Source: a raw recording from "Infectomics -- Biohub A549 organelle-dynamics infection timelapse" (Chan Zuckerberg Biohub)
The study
The archive films live A549 human lung adenocarcinoma cells carrying a fluorescent reporter, uninfected or infected with Zika or dengue virus, on a correlative label-free and light-sheet microscope. With this marker there are 45 dengue fields (five wells) and 9 uninfected fields (one well).

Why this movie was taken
It is one field of well A3, dengue virus at MOI 5, from a collection pairing organelle or protein markers with label-free imaging during infection. It was not chosen for what it shows and may be uneventful. Left: fluorescence, green = G3BP1 (cytosolic; gathers in stress granules), magenta = pAL40, a viral infection reporter; from general knowledge, not the record, such sensors are anchored in the endoplasmic reticulum and move into the nucleus once cut by the viral protease. Right: label-free phase of the same field, one plane. 67 frames, 30 min apart, 5 to 38 h after infection (taking the archive's 'hours post perturbation' as the first frame); 0.227 µm per pixel. Fluorescence is a projection that may not span the cells' depth, with gamma 0.7 and fixed contrast; the brightest parts can saturate. Bleaching, drift and focus are uncorrected.

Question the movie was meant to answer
Do G3BP1 distribution, the infection reporter and cell shape change over this period, and if so when and in which cells?

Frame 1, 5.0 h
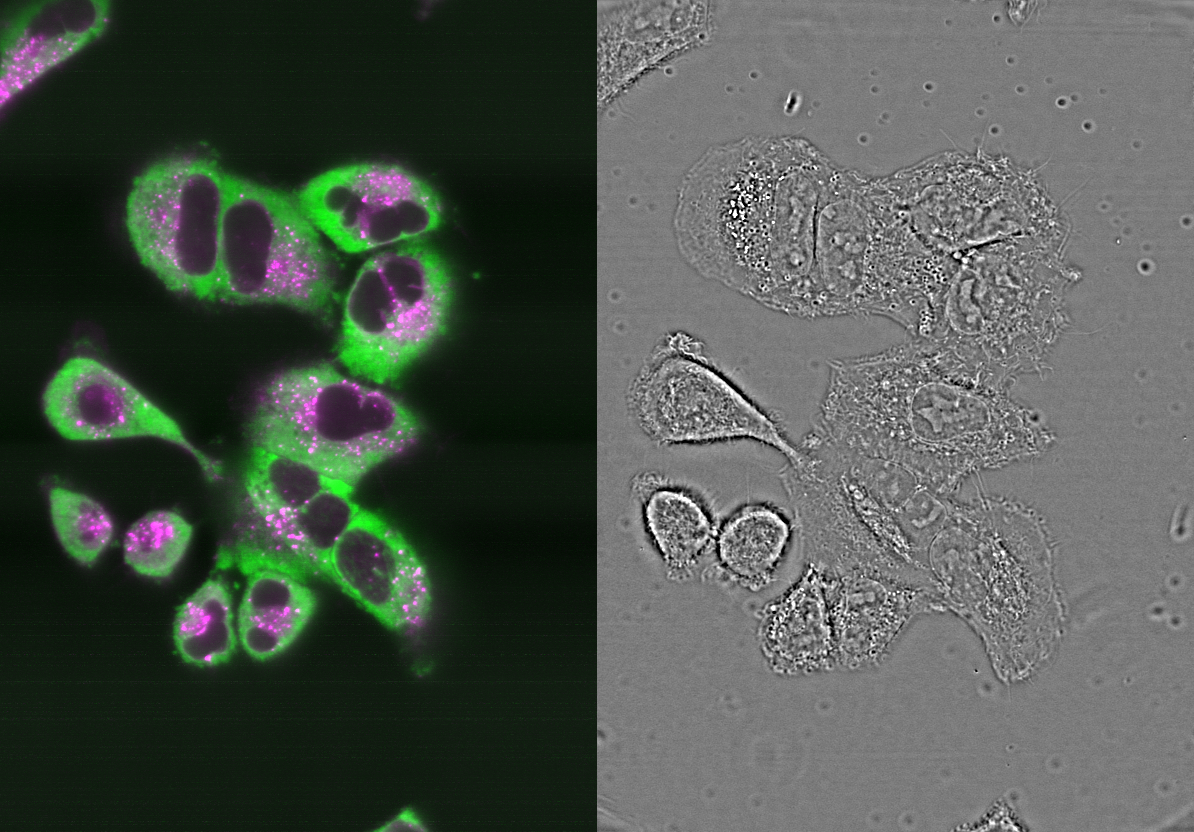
These A549 lung epithelial cells carry two reporters that watch different sides of a dengue infection. G3BP1 is an RNA-binding protein that normally stays dissolved in the cytosol; when stress kinases such as PKR stall translation, it condenses with untranslated mRNA into stress granules. Dengue makes double-stranded RNA that can trigger PKR, but in other work flaviviruses often suppress granule assembly, so either outcome is possible here. pAL40 should report viral protease made at the ER, moving into the nucleus once cut.

At 5 h, the cells look unstressed by the G3BP1 measure: the protein fills the cytoplasm smoothly, is excluded from nuclei, and forms no clear granules. pAL40 sits mostly in puncta clustered beside nuclei that remain dark, so most cells show no sign of protease activity, as expected while incoming genomes are probably only beginning to be translated. The puncta look more like vesicles or aggregates than an ER network, perhaps reporter in Golgi or lysosomes. The tapered cell has a faint nuclear haze, which could be early cleavage or signal from above or below its nucleus. Most cells are spread in a loose island with thin lamellae; two small, rounded neighbours may be recent daughters or poorly attached cells. Several nuclei are lobed or indented, a shape already present at this early stage.

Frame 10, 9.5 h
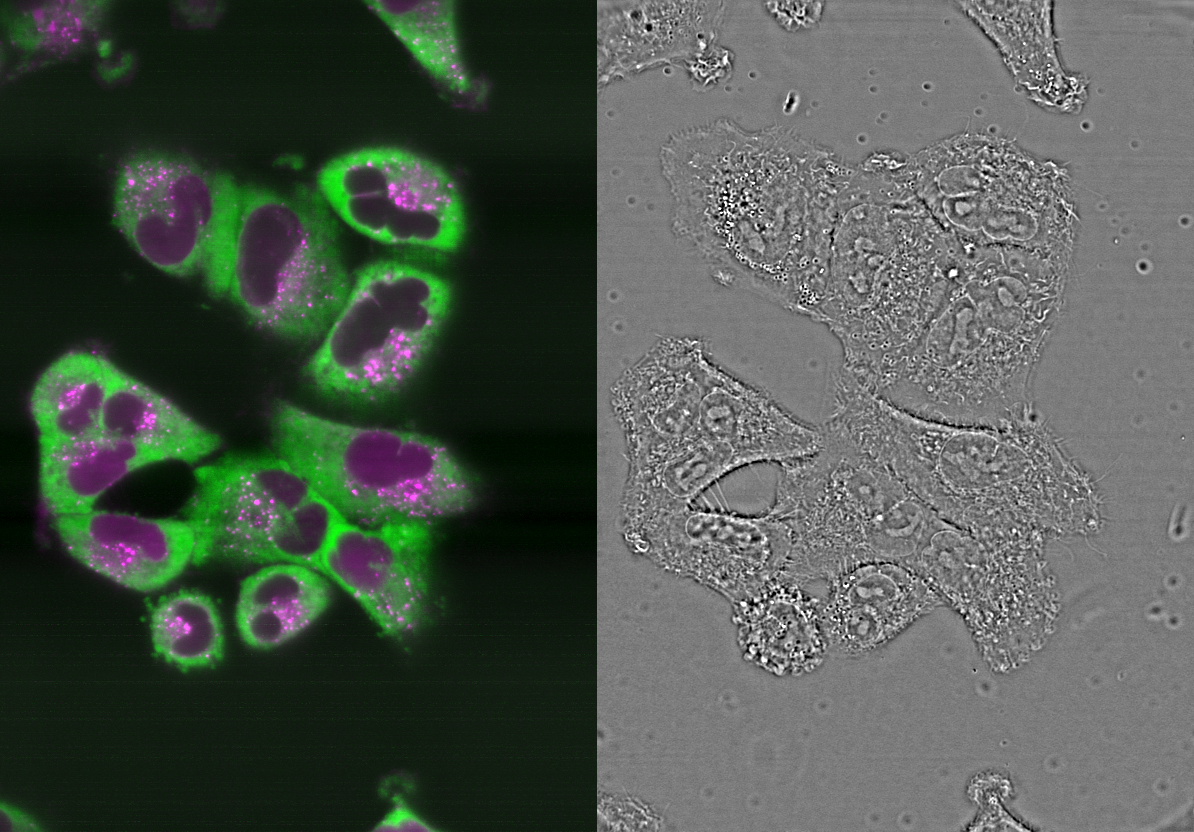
Dengue protease has probably become active in a subset of cells. Between about 8 and 9.5 h, pAL40 fills several previously dark nuclei, most clearly in the spread cell at the island's centre, its lower neighbour and the cells along the left edge, and more weakly in the upper-left pair. The two lobed-nucleus cells at the upper right stay dark, so a general rise in signal is unlikely. Mitosis could also let uncut reporter into re-forming nuclei, but the central cell brightened without dividing. Perinuclear puncta persist, so much of the reporter remains outside nuclei.

G3BP1 stays smooth in the cytosol even in pAL40-positive cells: no stress granules are visible, whether because PKR is not yet triggered or because the virus blocks assembly.

Infection has not stopped the cell cycle. The tapered cell divided by 6 h, so its earlier nuclear haze may not have been cleavage; its daughters then flattened and joined their neighbours. The earlier rounded pair also spread, supporting their being recent daughters.

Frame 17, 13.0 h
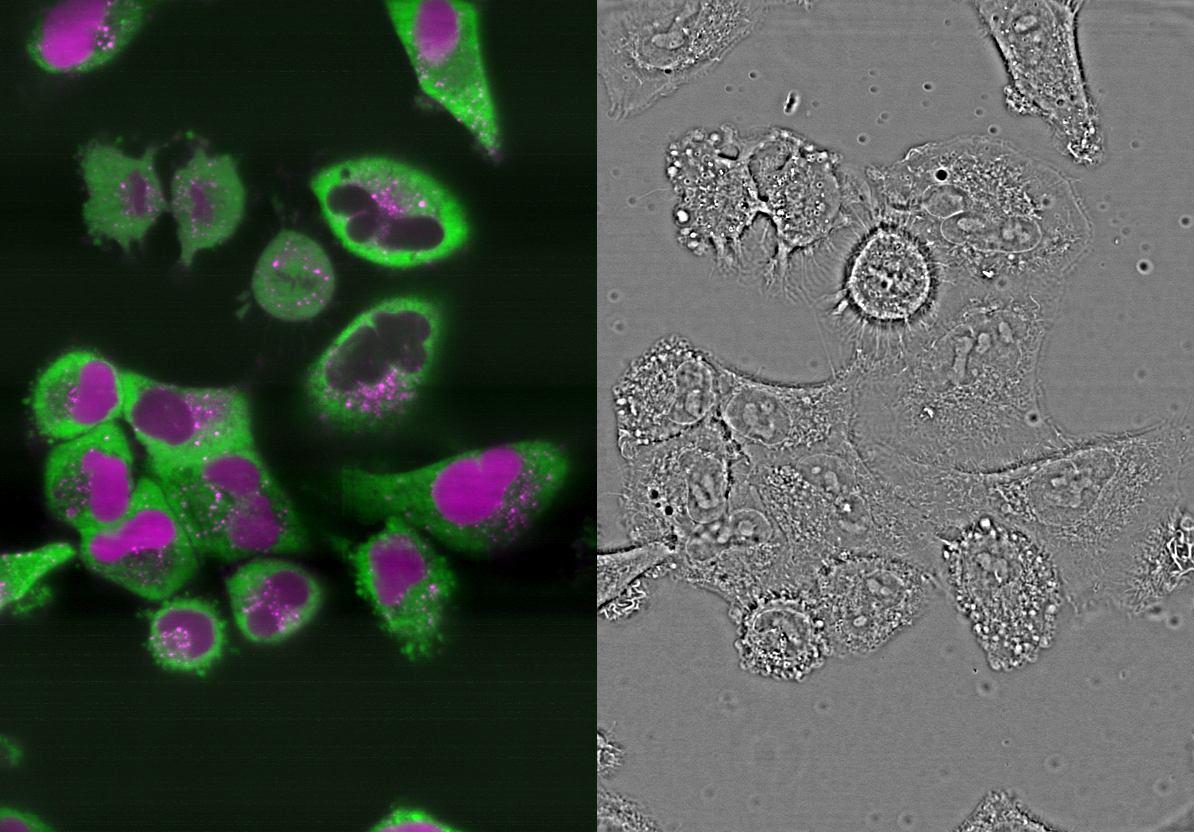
Dengue protease activity is probably rising through most of this island. pAL40 builds up steadily in the nuclei, fastest in the left-edge cells and the central cell, and more slowly in the binucleate cell and one left-cluster neighbour. Perinuclear puncta thin out in several of these cells, but uninfected cells of the same experiment lose theirs at least as fast over these hours, so this need not mean that uncut reporter is being consumed. The two lobed-nucleus cells keep their puncta and dark nuclei, so they are probably uninfected or lagging.

Reporter-positive cells still divide. The upper-left cell rounds by 12.5 h and is two daughters by 13 h, when its neighbour has also rounded up, with a dark, plate-like chromatin region. Both nuclei were positive beforehand, so mitosis did not cause that signal. It disperses when the envelope breaks down, then begins to reappear in the daughters' nuclei, consistent with nuclear import.

The cell below the centre retracts and its surface becomes knobbly, perhaps blebbing or early damage; the left-edge cells close their gap. G3BP1 remains diffuse, without stress granules.

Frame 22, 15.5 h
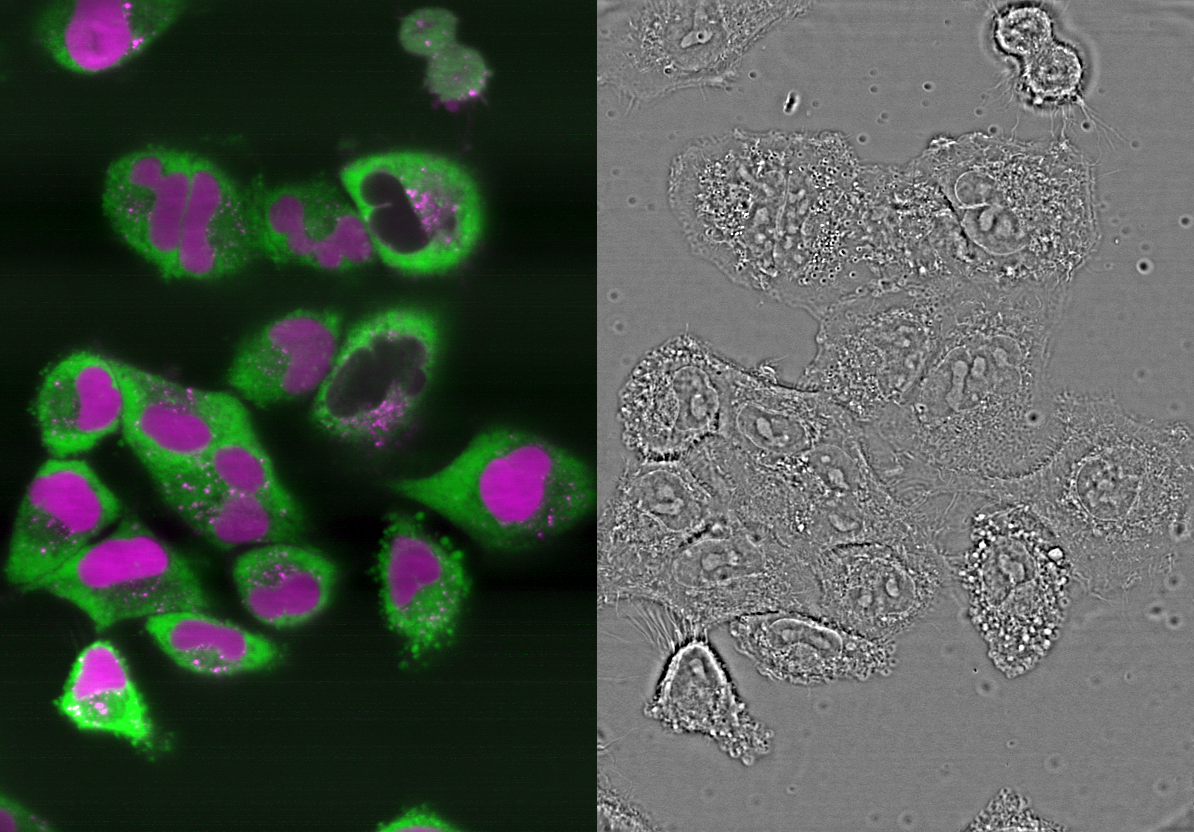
Division continues in cells that have probably already activated pAL40, and the cleaved reporter returns quickly to the new nuclei. The rounded cell of the last note has split by 13.5 h, and its daughters' nuclei, like those of the upper-left pair, are already positive. Refilling in about half an hour, against hours of gradual rise in interphase cells, suggests re-import of a pool cut before mitosis rather than new cleavage. These nuclei then become lobed as the daughters flatten. The positive cell at the upper right divides between 15 and 15.5 h, its reporter again dispersed.

pAL40 also catches up in the slower binucleate cell, its upper neighbour and the small lower cells, none of which divided, so mitosis cannot explain the rise. The two lobed-nucleus cells remain dark.

A strongly positive cell crawls in along the left edge and contracts; its brighter G3BP1 may just reflect thickness. The knobbly cell survives; its peripheral G3BP1 spots match surface protrusions, so I still see no convincing stress granules.

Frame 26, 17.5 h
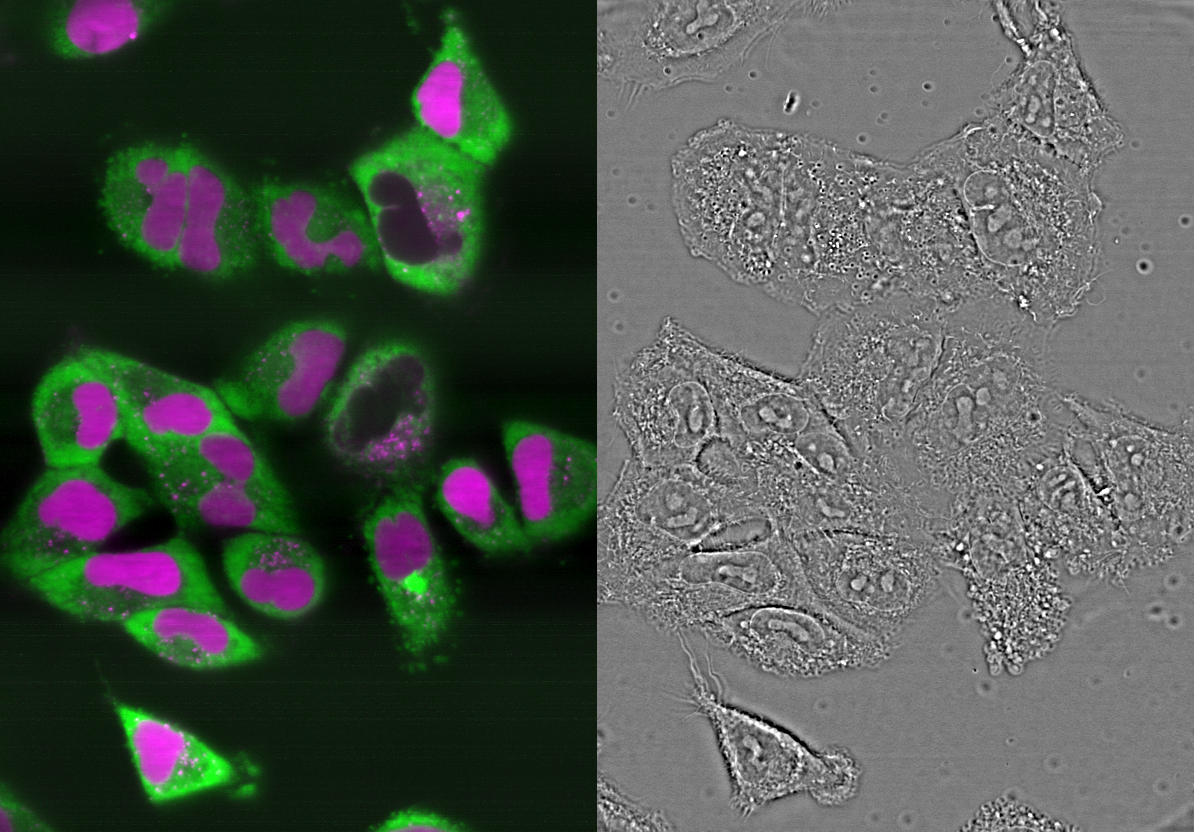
The knobbly cell below the centre makes the first marked G3BP1 change. By 16 h a single compact G3BP1 body appears beside its nucleus, and it persists to 17.5 h. Stress granules usually appear as many scattered spots, so one large, lasting body looks more like an aggresome-like deposit, a local pile-up of cytoplasm or engulfed cell material, though an unusually large condensate is possible. Its nucleus is only moderately pAL40-positive, while the strongest positives keep smooth G3BP1, so this is not a simple readout of protease activity. The cell also spreads a smooth lamella by 16.5 h and becomes less knobbly, so it is not simply dying.

Division continues: the positive cell at the right edge rounds by 16.5 h, dispersing pAL40, and its daughters' nuclei have refilled by 17 h. A daughter at the upper right refills by 16 h, then spreads against the upper lobed-nucleus cell. That cell shows the first trace of nuclear reporter from about 17 h, while the other lobed nucleus stays dark. The bright left-edge cell breaks contact and crawls away.

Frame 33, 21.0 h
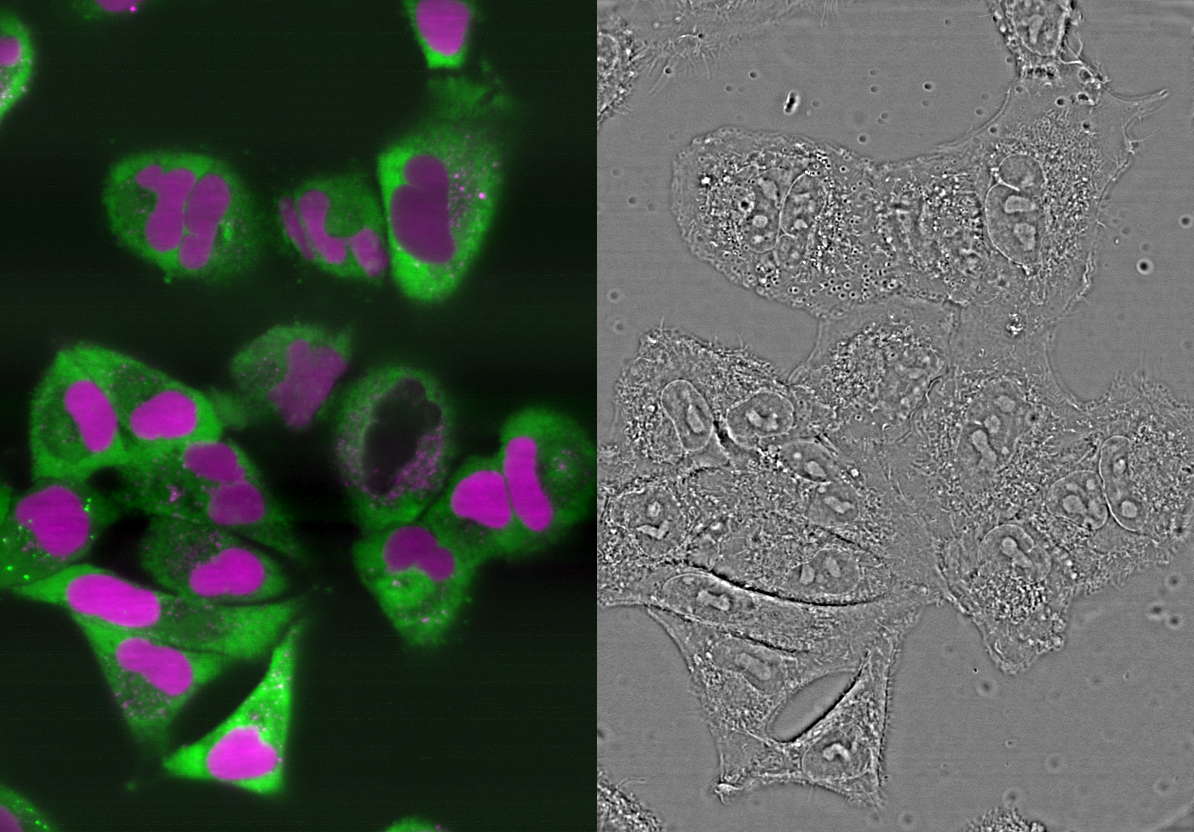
A strongly pAL40-positive cell at the left edge now makes the first convincing stress granule-like G3BP1 foci. Several small, separate spots appear in its cytoplasm by 18.5 h and are still there at 21 h, on both sides of the nucleus. Translation arrest, perhaps through PKR sensing viral RNA, is a plausible cause, but equally positive neighbours keep smooth G3BP1, so protease activity alone does not predict assembly.

The compact G3BP1 body in the formerly knobbly cell loosens from about 18.5 h into a broad, dim patch cupped by the indented nucleus. This weakens my aggresome-like reading: a reversible condensate or local cytoplasmic pile-up fits better. The cell also smooths and joins its neighbours.

The upper lobed-nucleus cell, which had shown only a trace of nuclear pAL40, fills steadily and roughly doubles its nuclear signal by 21 h. It did not divide, so this is probably late protease activity. The thinning of its puncta adds little, because uninfected cells lose puncta too. The other lobed-nucleus cell stays dark. The wandering bright cell has turned back and touches the island.

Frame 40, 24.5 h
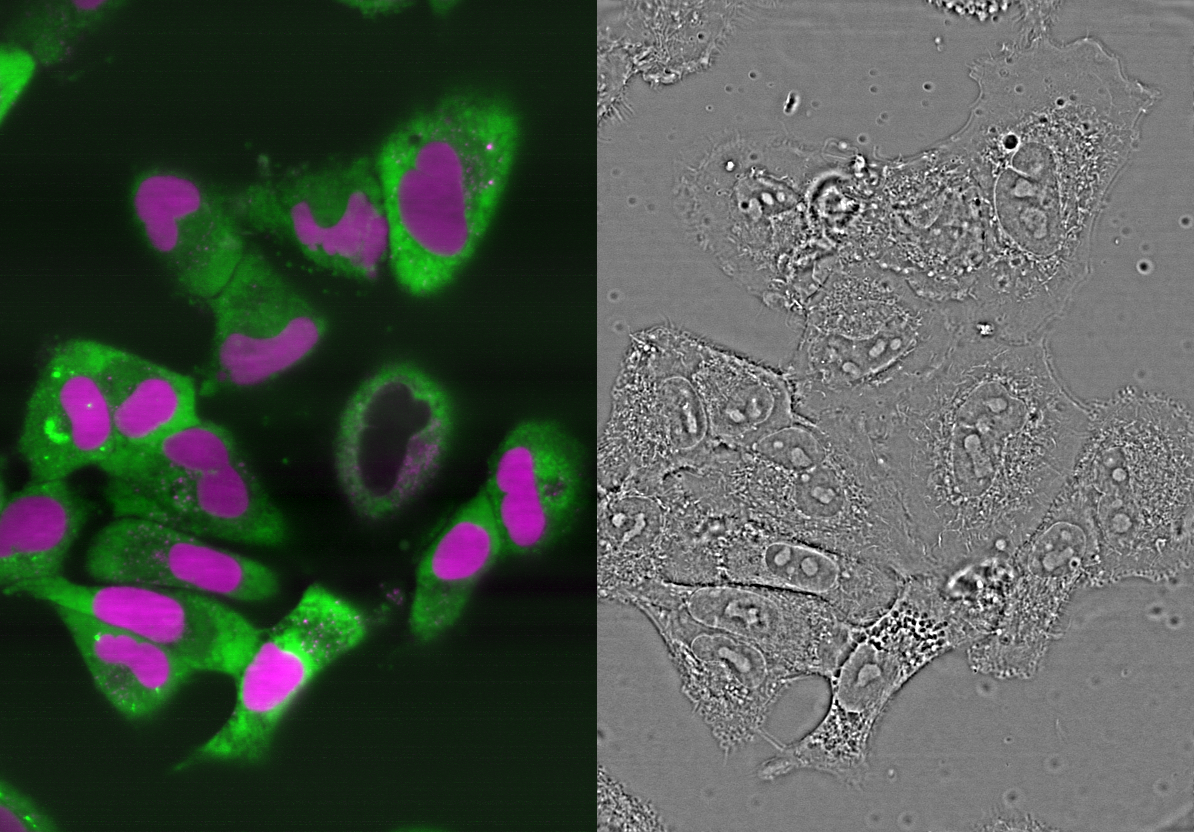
Two pAL40-positive cells die in this interval, in a way that looks apoptotic. One of the upper-left pair collapses into a blebbing ball by 21.5 h and a shrivelled remnant by 23 h. The cell that had carried the compact G3BP1 body retracts onto fibres at 21.5–22 h, blebs by 23 h and loses its nuclear reporter by 23.5 h, so its earlier recovery was only temporary. Both were only moderately positive, while the strongest positives survive: reporter level does not predict death here. Infection is a plausible cause, not a proven one.

By 23.5 h the upper cell of the left cluster forms several G3BP1 foci and a larger clump beside its nucleus, still present at 24.5 h. The left-edge cell's foci are bright until about 22 h, then fade, and only a few faint ones are left at 24.5 h, which suggests gradual disassembly, though part of the cell lies out of view.

The wandering bright cell reaches the second corpse and fills with dark vesicles, perhaps stress or uptake of debris. The remaining lobed-nucleus cell stays dark.

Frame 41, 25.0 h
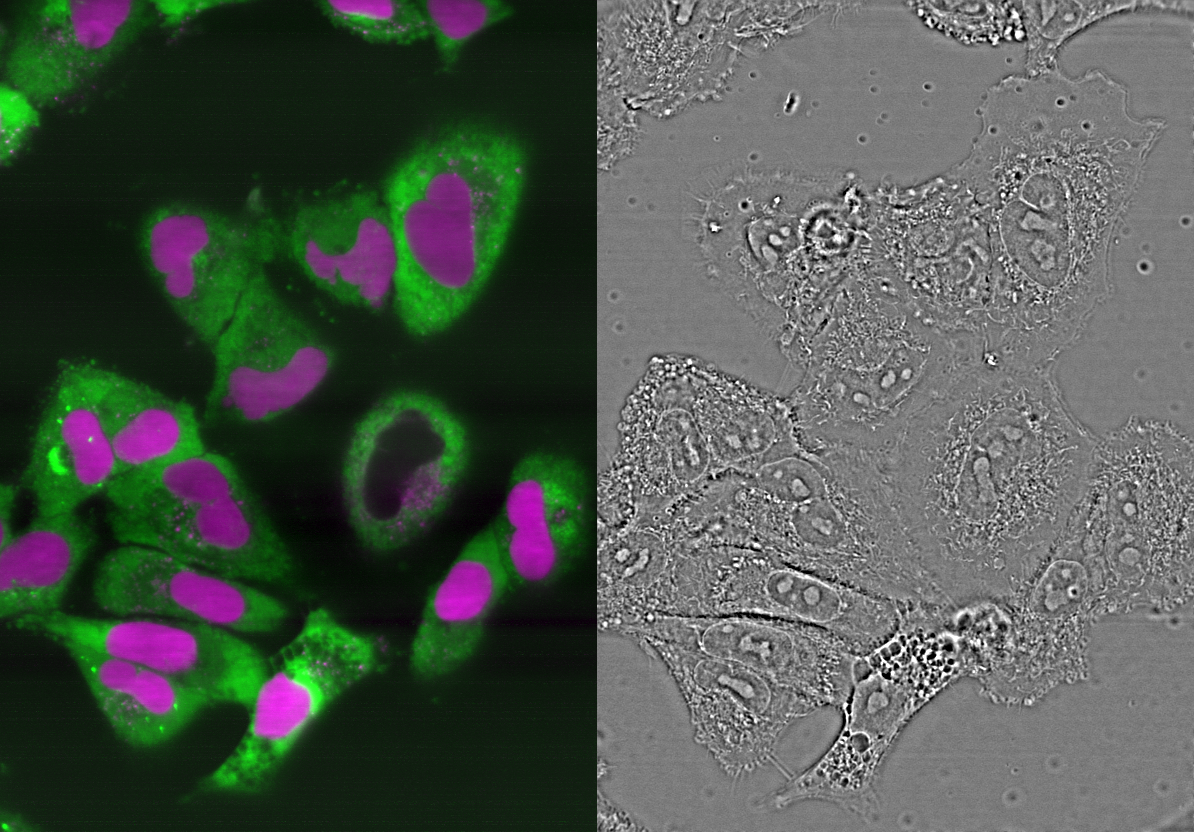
The wandering, strongly pAL40-positive cell is vacuolating fast. In half an hour its small dark vesicles give way to a foam of large vacuoles on both sides of the nucleus, and G3BP1 is squeezed into thin walls between them, so these compartments contain no cytosol. Growth this quick suggests fusion or fluid swelling of endosomes, lysosomes or ER; in other cells, Zika virus can cause extensive ER-derived vacuoles and paraptosis-like death [PMC6971992]. Because vacuoles also fill the end away from the corpse, uptake of debris is a less likely full explanation. The nucleus still holds its reporter and the cell stays attached, so it is not dead.

The upper left-cluster cell keeps its G3BP1 clump and foci, and the lowest cell of that cluster shows several small foci in both frames, so possible stress granules are not confined to one cell. The vacuolating cell forms none that are distinct. The lobed-nucleus cell remains dark, its puncta gathered in the nuclear indentation.

